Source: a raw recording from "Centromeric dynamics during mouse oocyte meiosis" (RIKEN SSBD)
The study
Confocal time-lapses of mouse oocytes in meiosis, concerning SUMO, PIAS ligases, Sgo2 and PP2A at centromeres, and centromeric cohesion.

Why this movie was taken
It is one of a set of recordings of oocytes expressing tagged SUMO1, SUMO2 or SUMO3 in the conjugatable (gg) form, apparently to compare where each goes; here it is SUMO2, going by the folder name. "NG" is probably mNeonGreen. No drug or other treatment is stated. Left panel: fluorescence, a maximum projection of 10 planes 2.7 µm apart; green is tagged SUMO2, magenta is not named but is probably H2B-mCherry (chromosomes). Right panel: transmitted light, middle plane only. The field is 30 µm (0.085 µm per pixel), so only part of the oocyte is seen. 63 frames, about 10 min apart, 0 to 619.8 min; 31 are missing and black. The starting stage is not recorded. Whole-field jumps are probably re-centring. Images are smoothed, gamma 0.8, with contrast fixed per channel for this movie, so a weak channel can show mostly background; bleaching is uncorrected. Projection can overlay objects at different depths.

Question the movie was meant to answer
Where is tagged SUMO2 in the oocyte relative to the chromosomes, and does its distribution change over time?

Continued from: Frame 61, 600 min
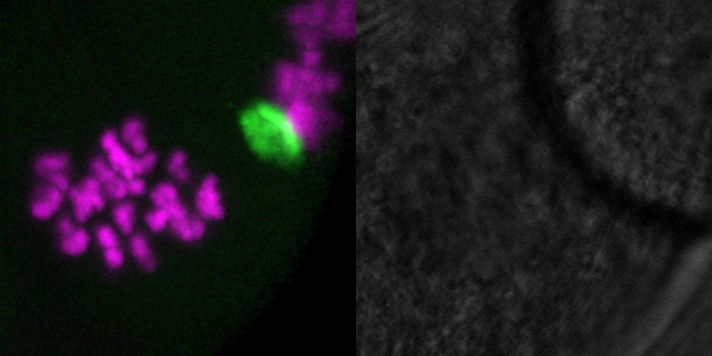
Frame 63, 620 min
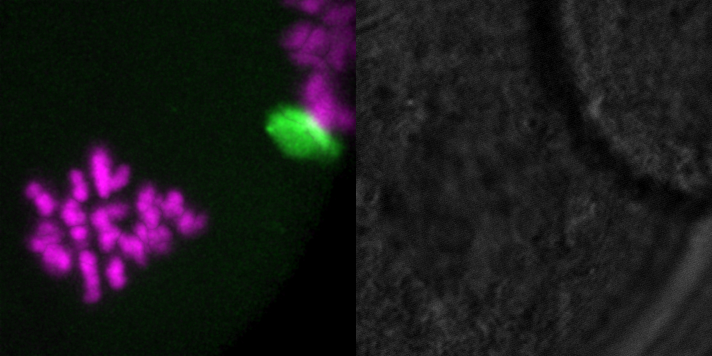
The oocyte's dyads are turning onto a more common axis in prometaphase II, but they have not continued closing into a plate. The set's depth falls from about 13 to 11.5 µm at 610 min, then returns to about 13 µm, while its width stays near 15–16 µm. Rods up to about 4.5 µm long swing from slanting toward parallel, and gaps open around them. This fits a forming bipolar spindle orienting dyads whose attachments are still being revised, although tilt could contribute.

The SUMO2-rich body again shifts with the polar body margin, by 2–3 µm, while the dyads move mainly the other way. Their separation grows from about 14 to 18 µm, mostly after 610 min, so drift alone cannot explain it. The body's size holds and it shows internal streaks, perhaps the texture of a midbody remnant. The polar body's H2B resolves into distinct lobes, further favouring condensed chromosomes.

SUMO2 foci are no longer detectable on the dyads at this contrast, so its loading onto chromosomes at the end of meiosis I was transient. What remains is the body at the division boundary and a diffuse cytoplasmic pool that has risen steadily since nuclear breakdown.

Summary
The oocyte resumes meiosis, moves its chromosomes with an unlabelled, probably bipolar spindle, and separates homologues. At 0 min, SUMO2 fills the germinal vesicle around partly decondensed chromatin. Between 10 and 70 min the nucleus breaks down, SUMO2 falls to near background, probably largely by dilution, and condensed bivalents appear. They share an orientation by 150 min, congress from 170 to 230 min, then loosen and regather repeatedly, probably while kinetochore attachments are corrected. By 430 min most form a band of parallel, apparently stretched rods. Anaphase I begins between 450 and 470 min: two sets stand at least 23 µm apart, as expected once separase cuts arm cohesin. By 510 min SUMO2 coats a compact chromosome clump; it resolves into patches and foci by 540–560 min and fades by about 580 min as the probable oocyte dyads spread in prometaphase II. From 560 min a SUMO2-rich body lies near the polar body boundary. No plate forms by 620 min.

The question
Tagged SUMO2 clearly changes distribution. At 0 min it fills the nucleus, with foci overlapping some chromatin clumps and others apart from chromatin. In prometaphase I it is a dim cytoplasmic pool that rises steadily, with a faint haze around the chromosomes and one fading focus that lasts to 110 min; no clear chromosomal peak is seen until at most a weak one at 430–470 min. At meiosis I exit it is about twofold enriched on chromosomes (510–540 min), then restricted to about twenty foci (560 min), and undetectable on dyads by 600–620 min. Equally bright H2B earlier gives no such signal, so this is not bleed-through. The foci could be centromeric, but no centromere is labelled. Weak SUMO2 at other stages is not excluded, and missing frames hide the nuclear loss, the start of loading and cytokinesis.

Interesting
1. SUMO2 loads onto chromosomes at the end of meiosis I and is lost as meiosis II begins. Other SUMO2 oocytes of the set load at the same stage. Earlier work places SUMO2/3 at centromeric regions in MI and MII mouse oocytes (reviewed in PMC8206635). Falling CDK1 activity, PIAS ligases or SENP proteases could set this window; the timing is clear, the cause is a guess. Centromere co-labelling, PIAS or SENP loss and a non-conjugatable SUMO2 would test it.

2. The SUMO2-rich body follows the polar body margin from 560 to 620 min while the dyads move away. Such a body also appears at the division boundary in the other SUMO2 oocytes, so a midbody or its remnant is likely, though when it formed here is hidden. Full-depth imaging with tubulin and MKLP1, SUMO2/3 immunostaining and an untagged control would test this.

3. Bivalents gather by 230 min, spread again by 280 min, and homologues separate only after 450 min. This could be attachment correction before anaphase. The spreading is clear in projection, but spindle tilt could contribute. Three-dimensional tracking of kinetochores and tubulin, with partial Aurora B/C inhibition, would separate these.

